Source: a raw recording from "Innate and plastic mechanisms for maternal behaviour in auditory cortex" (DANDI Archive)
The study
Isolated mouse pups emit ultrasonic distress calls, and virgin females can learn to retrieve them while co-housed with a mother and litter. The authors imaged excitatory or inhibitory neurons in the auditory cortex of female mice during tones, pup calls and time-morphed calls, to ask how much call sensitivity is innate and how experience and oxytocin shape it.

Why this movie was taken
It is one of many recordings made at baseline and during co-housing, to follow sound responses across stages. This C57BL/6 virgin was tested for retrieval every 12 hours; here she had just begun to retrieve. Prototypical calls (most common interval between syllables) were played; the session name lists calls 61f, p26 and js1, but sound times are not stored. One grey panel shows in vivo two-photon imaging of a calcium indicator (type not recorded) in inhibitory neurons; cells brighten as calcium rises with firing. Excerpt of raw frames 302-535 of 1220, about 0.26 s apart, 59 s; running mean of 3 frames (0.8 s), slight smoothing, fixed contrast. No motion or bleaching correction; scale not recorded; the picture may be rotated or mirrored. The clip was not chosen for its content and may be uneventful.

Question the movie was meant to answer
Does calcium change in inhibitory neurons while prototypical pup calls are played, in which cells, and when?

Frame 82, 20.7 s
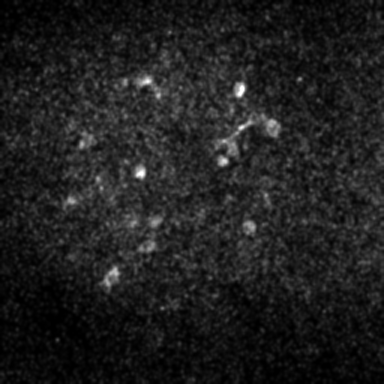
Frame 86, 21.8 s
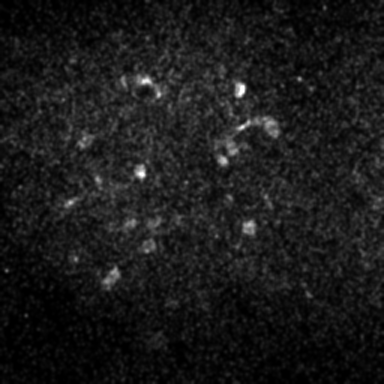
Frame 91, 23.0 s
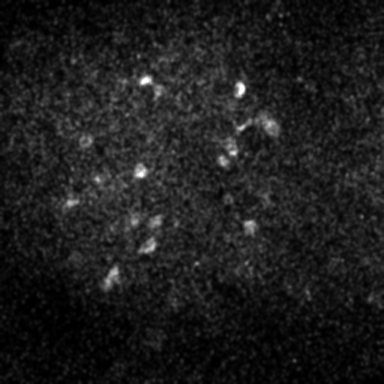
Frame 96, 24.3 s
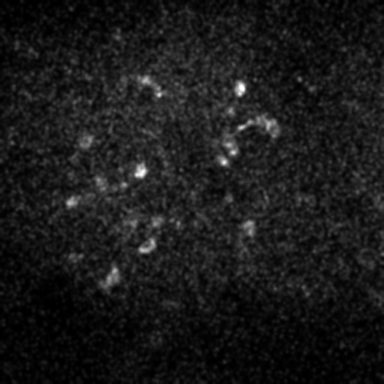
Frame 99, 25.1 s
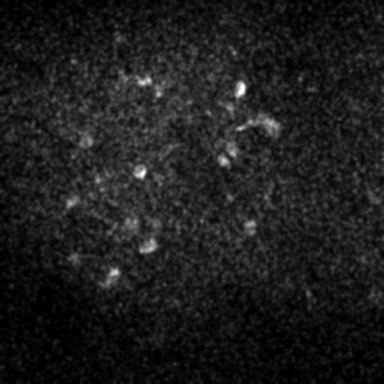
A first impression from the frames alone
Left-sided neuropil brightenings recur about every 2-2.4 s for five cycles. Seen: the notes place left-sided hazes near 21.0, 23.2, 25.6, 27.6-28.2 and 29.7-30.0 s. The sheets agree, with haze at 20.7, 23.0-23.6, 25.6 and 30.0 s and darker neuropil at 21.8, 24.3, 26.9, 28.9 and 31.5 s. The notes treat these as separate events, but the gaps are nearly equal, and no comparable train is obvious before 20 s or after 31 s. Inference: this could be a slow network rhythm, repeated responses to a regularly spaced stimulus block, or an arousal or breathing rhythm. At about 3.9 frames/s, a faster respiratory or cardiac rhythm could alias to this period, and the brevity of the 21.0 s event favours movement for at least that one. Five events are few, and the timing was assembled after the fact.

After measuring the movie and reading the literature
Five evenly spaced haze flashes, rhythm unproven
The fine mesh around inhibitory nerve cells in a mouse's auditory cortex brightened five times, about 2.2 seconds apart and most strongly on one side, but one run of five seen once in six movies cannot show a true rhythm, and its trigger is unknown.

What cannot be tested comes first. Sound times, face, pupil and breathing were not recorded, and only 234 of 1220 raw frames are here. Cause and rhythm both need those.

Between labelled inhibitory cells lies a diffuse glow, probably their axons and dendrites. From 21 to 30 s it flared five times. All five are real: peaks of 145-202 units over a median of 124 with robust SD 5.6; nothing else in the minute exceeds 136. All five are left-weighted but spread over much of the bright field. They are mainly neuropil: the 25.6 s flare raised 5 of 15 cells above their surround and lowered 1; in the other four 0-1 of 15 rose, and at the fifth 3 of 15 fell.

Movement is an unlikely source. The image moved about 0.1 px in the episode, and a jolt of about 2.3 px later left the left glow at 0.03 or less, though the right reached 0.16. Depth motion is not excluded: the blur term at the largest flare was z -2.9. A light leak fails, since the dark corner rose 8 units against 57, although it co-varied (r 0.74). Banding was inconclusive.

The spacing is nearly even. I first judged that smoothing created this; the check went against me. Event centroids give CV 0.064 after undoing the running mean and 0.067 before. The brightest single frames give 0.20, but that measure ignores the width of the third flare. In simulation an exact clock gives a median of 0.035, 95th percentile 0.063. Yet smoothed noise gives an equally regular run of five in 2-10% of clips, and this run was picked afterwards. Band excess is absent before 20 s and after 31.5 s. None of five other movies repeats five large flares; 1 of 70 windows of small bumps is as even.

In the same mouse before co-housing, 2 of 7 flares share the left map (r 0.90, 0.76) and 5 do not; in its other first-retrieval movie 0 of 3 do. A stable left territory is a weak lead.

I favour a cluster of ordinary transients (60%) over regular sounds (15%), a slow rhythm (12%) or movement (7%). The nearest opened paper shows neuropil bouts in striatal cholinergic interneurons; what is left as new is one near-even run in inhibitory auditory neuropil. The source paper could not be opened.

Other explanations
Likelihoods concern the main reason for the train; the first is the best explanation at about 60%.

1. Regularly spaced sounds, about 15%. For: sounds were played; centroid spacing is near-even. Against: a fixed 2.2 s schedule throughout should not stop at 31 s, and no other movie repeats five. A short block is not excluded. Sound times absent: untestable. Unevenly timed sounds could also trigger the cluster in the best explanation.

2. Slow network rhythm near 0.45 Hz, about 12%. For: centroid CV 0.064, band excess in the episode. Against: five cycles in 1 of 6 movies, fourfold spread in left dF/F, brightest-frame CV 0.20, excess absent before and after.

3. Movement or focus shift, about 7%. Against: shift SD 0.10-0.13 px in the episode; fitted displacement within 1 SD at the frames checked; a real jolt of about 2.3 px at 39-40 s left the left side at 0.03 or less. For: during that jolt the right reached 0.16; the blur term at 25.9 s was z -2.9 and at 23.0 s the contrast term was z 1.9; frame similarity fell with haze (r -0.77), though added haze alone would do that. Depth motion is not excluded.

4. Aliased heartbeat or breathing, about 2%. Against: confined to about 10 s and fourfold in size. The line-banding test was inconclusive and respiration was not recorded.

5. Epileptiform discharges, about 2%. Untested.

6. Lamp, gain or light leak, about 1%. Against: dark corner +8 units against +57 on the left at 25.6 s. For: corner co-varies, r 0.74.

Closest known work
Nearest opened: PMC6338468 (passages). Interneuron-specific GCaMP6s in striatal cholinergic cells shows bouts of synchronous, widespread neuropil fluorescence that precede somatic signals, attributed mainly to back-propagating spikes. Same: neuropil bouts in a labelled interneuron class. Differs: striatum, one-photon microendoscope. Left as new: the same kind of event in inhibitory neuropil of auditory cortex, with one near-even five-event run in one movie.

PMC9950142 (opened): two-photon neuropil tracks field potential and slow oscillations; excitatory Thy1-GCaMP6f, somatosensory cortex, anaesthetised.

PMC13326863 (opened): brief spontaneous or sound-evoked whisker movements with body twitches are represented in auditory cortex; excitatory somata.

PMC10238096 (opened): cholinergic and noradrenergic axons track arousal; resting mice make frequent twitches under 0.5 s.

PMC11424404 (opened): VIP cells shape how facial motion relates to V1 spiking.

PMC8387235 (passages): related maternal study, photometry and single units; passages read show no such train.

PMC6476345 and PMC6751373: abstracts only.

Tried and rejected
Withdrawn: the claim that even spacing depends on smoothing. It rested on the single brightest restored frame (CV 0.20); centroids of the same restored events give CV 0.062-0.069, and a periodic control passed through the same pipeline confirms that centroids are the steadier measure.
Narrowed: the stable left territory, from two chosen flares to 2 of 7.
Row and column profiles: both showed a gradient in event 1 because its map differs, so scan order and sub-frame timing stay unsettled.
Fine-scale maps: between-event dF/F correlations only 0.10-0.41, probably noise-limited; coarse maps were used.
Whole-clip spectrum: not proof of rhythm, carried by one episode.
Could the processing have made it? A 3-frame mean alone spaces small noise bumps about 1.9-2.5 s apart (AR 0 and 0.4), and gives a five-bump run with CV <=0.065 in 7-10% of such clips, but not flares of this height. The excerpt (234 of 1220 raw frames) could hide more trains or make this one look special. No projection was used.
One script returned nothing and was rerun in lighter form.

